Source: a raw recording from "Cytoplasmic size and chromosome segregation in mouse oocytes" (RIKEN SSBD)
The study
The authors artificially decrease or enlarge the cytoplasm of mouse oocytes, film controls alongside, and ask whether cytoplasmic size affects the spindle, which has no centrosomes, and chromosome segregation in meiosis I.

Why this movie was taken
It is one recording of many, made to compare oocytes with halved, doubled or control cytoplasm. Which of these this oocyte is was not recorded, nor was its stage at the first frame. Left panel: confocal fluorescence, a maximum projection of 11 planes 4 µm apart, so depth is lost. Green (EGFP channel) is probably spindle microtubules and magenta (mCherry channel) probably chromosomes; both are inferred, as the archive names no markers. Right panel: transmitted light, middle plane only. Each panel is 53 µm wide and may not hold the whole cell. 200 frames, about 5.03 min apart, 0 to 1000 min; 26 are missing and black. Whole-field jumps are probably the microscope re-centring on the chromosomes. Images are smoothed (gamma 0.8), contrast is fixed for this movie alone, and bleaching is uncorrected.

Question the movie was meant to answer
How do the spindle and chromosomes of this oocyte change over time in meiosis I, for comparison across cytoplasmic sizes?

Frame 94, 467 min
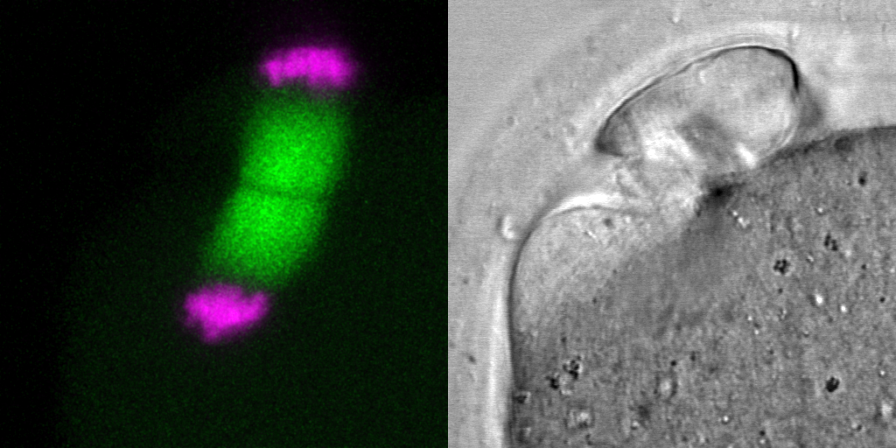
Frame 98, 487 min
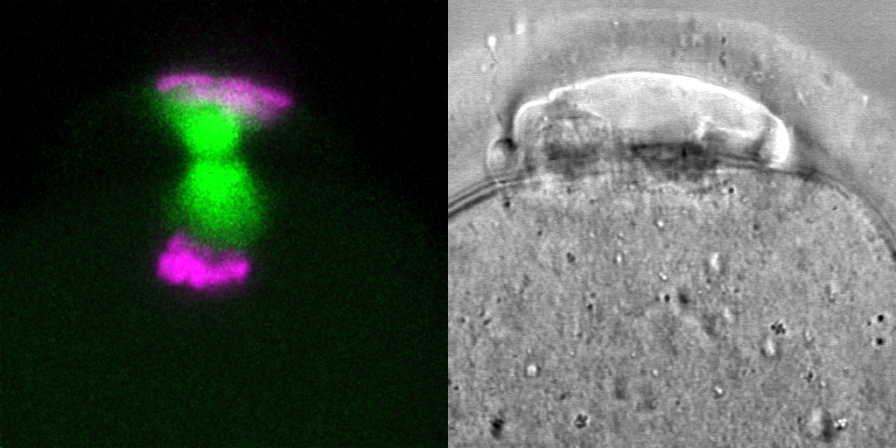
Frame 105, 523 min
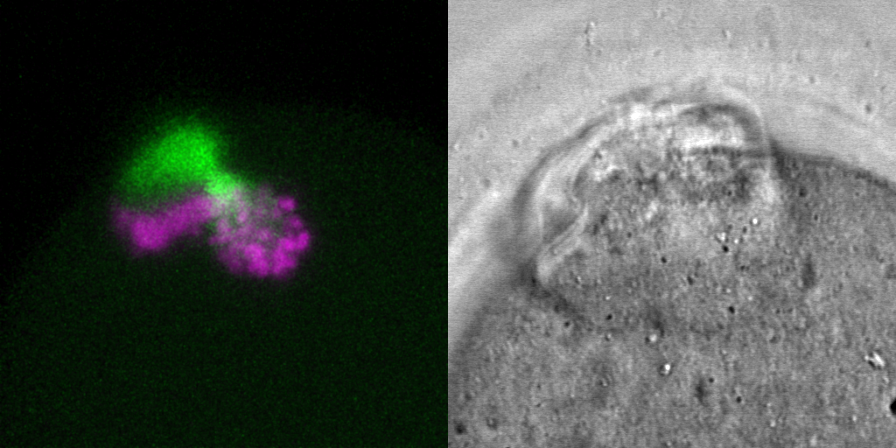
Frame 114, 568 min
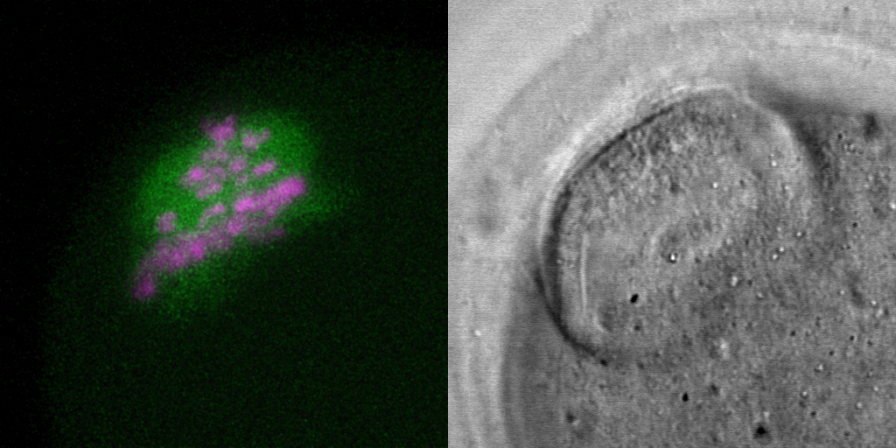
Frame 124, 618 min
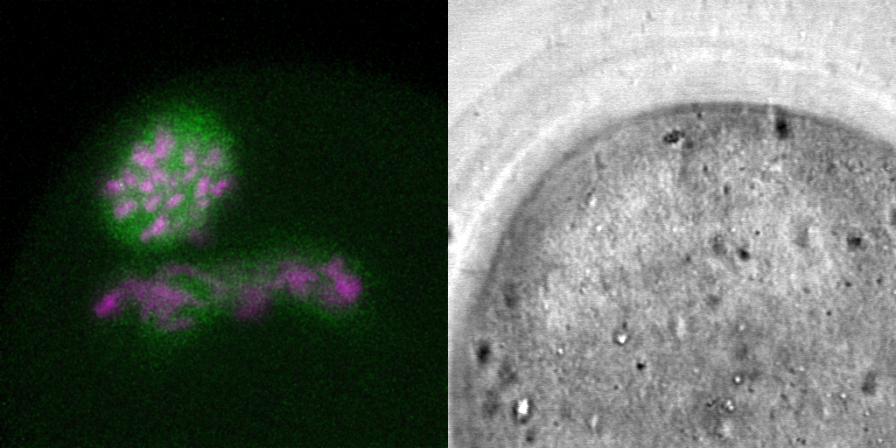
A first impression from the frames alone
The oocyte half of the anaphase spindle is dismantled well before the polar-body half. Frames: at 487 min the microtubule reporter is about equally bright on both sides of the neck. By 513 to 523 min the oocyte half has shrunk and dimmed, while the polar body keeps a broad bright cap that fades only by about 543 min. At 523 min the oocyte's chromosomes are already resolved as a rosette, whereas the polar-body set is a merged sheet. Known: mammalian oocytes raise Cdk1 activity again straight after meiosis I, and Cdk1 weakens binding of several microtubule-associated proteins. Inference: the two compartments may already differ in cell-cycle state while a microtubule bridge still joins them, so the neck may act as an early diffusion barrier, or Cdk1 reactivation may be local to the oocyte. Tilt or depth could dim one half, but it would not obviously account for the matching difference in chromosome state.

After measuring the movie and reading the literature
Egg side resets before its polar body
In all three unequal divisions examined, the egg-side half of the old spindle fades and the egg's chromosomes come apart from one another before the same happens in the polar body; why is untested.

What cannot be tested comes first. No Cdk1 sensor and no dye-exchange experiment were filmed, and only maximum projections are available, so the cause, the idea of a closed neck and the true 3D signal remain open.

What is seen: at the end of meiosis I a mouse oocyte pinches off a polar body and enters meiosis II directly. In the main movie the two spindle halves carry equal signal at 467-477 min (ratio 1.02-1.03). The polar-body half then leads, 1.11 at 487 min and 1.64 at 518 min. The oocyte half reaches 60% of its peak about 20 min earlier by sum or median, but only about 4 min earlier by the brightest pixels, because a knot by the neck survives. Over the same minutes the oocyte's chromosomes separate by eye, while the polar-body set is a merged sheet.

The order repeats in 3 of 3 unequal divisions. L21 is clear, reaching 1.85 with a lag of 40 min or more. L10 is weaker: the ratio reaches 1.77, but the lag is 14 min by sum and 4 min by the other measures, and the excess was present before the neck narrowed. The chromosomes give firmer evidence. In both cells the oocyte set separates first and the polar-body set follows, about 40-50 min later in L10 and only partly after about 100 min in L21. The polar body seems to do the same thing late. In L21 a microtubule strand still crosses the neck at that point.

L36, dividing almost equally, has no lasting bias, yet its ratio swings from 1.45 to 0.24, as much as the effect elsewhere. It cannot count as a clean negative control, and it warns that projected ratios wander.

The best reading, about 50%, is that the oocyte re-enters M phase before its polar body. Blocking Cdk1 late in meiosis I leaves the central spindle in place, which fits, but the link here is inference. Retained spindle protein in a tiny polar body could prolong its microtubules, though not delay its chromosomes. Projection and bundling could inflate the microtubule ratio, though they would not by themselves give late chromosome separation in compact clumps.

The nearest paper opened describes the meiotic midbody cap: a structure that keeps new protein in the egg and disappears in symmetric division. It reports more growing microtubules on the egg side at an earlier stage. What remains new is the order and lag of spindle loss and chromosome separation. The source paper could not be opened; its abstract is silent. Many published films may already show this unremarked, so novelty is modest.

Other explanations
1. Reporter and tubulin retention: protein freed in the tiny PB stays concentrated, while in the oocyte it is diluted, so PB microtubules last longer with no cell-cycle difference. For: PB cytosol ends above oocyte level (L10 0.91-1.21 over f100-106, L21 1.09-1.19 at f133-135). Against: does not explain late PB chromosome separation; in L21 the spindle ratio rises while PB cytosol is still dimmer (0.65-0.83, f118-127). About 22%, possibly as a contributor.
2. Geometry, depth or maximum projection: the PB half is bundled, compressed, perhaps nearer the objective. A maximum projection can exaggerate a narrow bundle and the sums are not true 3D sums. For: L10 excess at f90-96; PB rotates over the oocyte in the main movie; L36 swings without any PB. Against: same sign in three orientations, rises with time, and chromosomes agree. It could account for much of the size of the microtubule ratio. About 18%.
3. PB chromosomes merely flattened or confined. For: main-movie sheet lies flat; small PB leaves little room. Against: PB sets in L21 and L10 are compact clumps that resolve late while still confined. About 8%.
4. Saturation, bleaching or wrong identity: unlikely. About 2%.

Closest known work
PMC10654508 (opened, passages read), the nearest. Same: mouse telophase I midzone differs between egg side (ball) and PB side (socket); a midbody cap keeps newly made proteins in the egg before abscission; asymmetry is lost in compressed, symmetric division. Different: structure and EB3 comets, with microtubules MORE abundant on the egg side in early telophase, the opposite direction to the late-stage excess here; no disassembly order or chromosome timing found in the passages read.
PMC4418673 (opened, passages read). Same: Cdk1 inactivity linked to a persistent central spindle. Different: drug effects; the two compartments were not compared over time.
PMC6168559 (opened, passages read). Same: Cdk1 and cyclin B1 around anaphase I. Different: protrusion, not later timing on each side.
PMC7341875, PMC3179692 (opened, searched inside): no matching result found.
Left as new: the order of spindle-half loss and chromosome separation in oocyte and PB, with measured lags.

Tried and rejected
Diffusion-barrier test from PB versus oocyte cytosol: noisy (L21 0.94, 0.63, 1.19 at f130, f131, f133) and contaminated by spindle haze; gives no evidence for a barrier. Automatic chromosome texture in the main movie: fails after f101 by overlap, and edge-on sheets score high before it. Texture in L21: the oocyte set was already somewhat higher at f116-120, and often cut by the field edge from f125. 90th-percentile intensity: shows little lag in the main movie and L10. L36 as a negative control: too unstable and abnormal; which daughter is larger was not tracked through. Size-scaling claim dropped: one near-equal division, treatments unknown. True 3D sums, the first reader's main test, are impossible because only projections are deposited here.

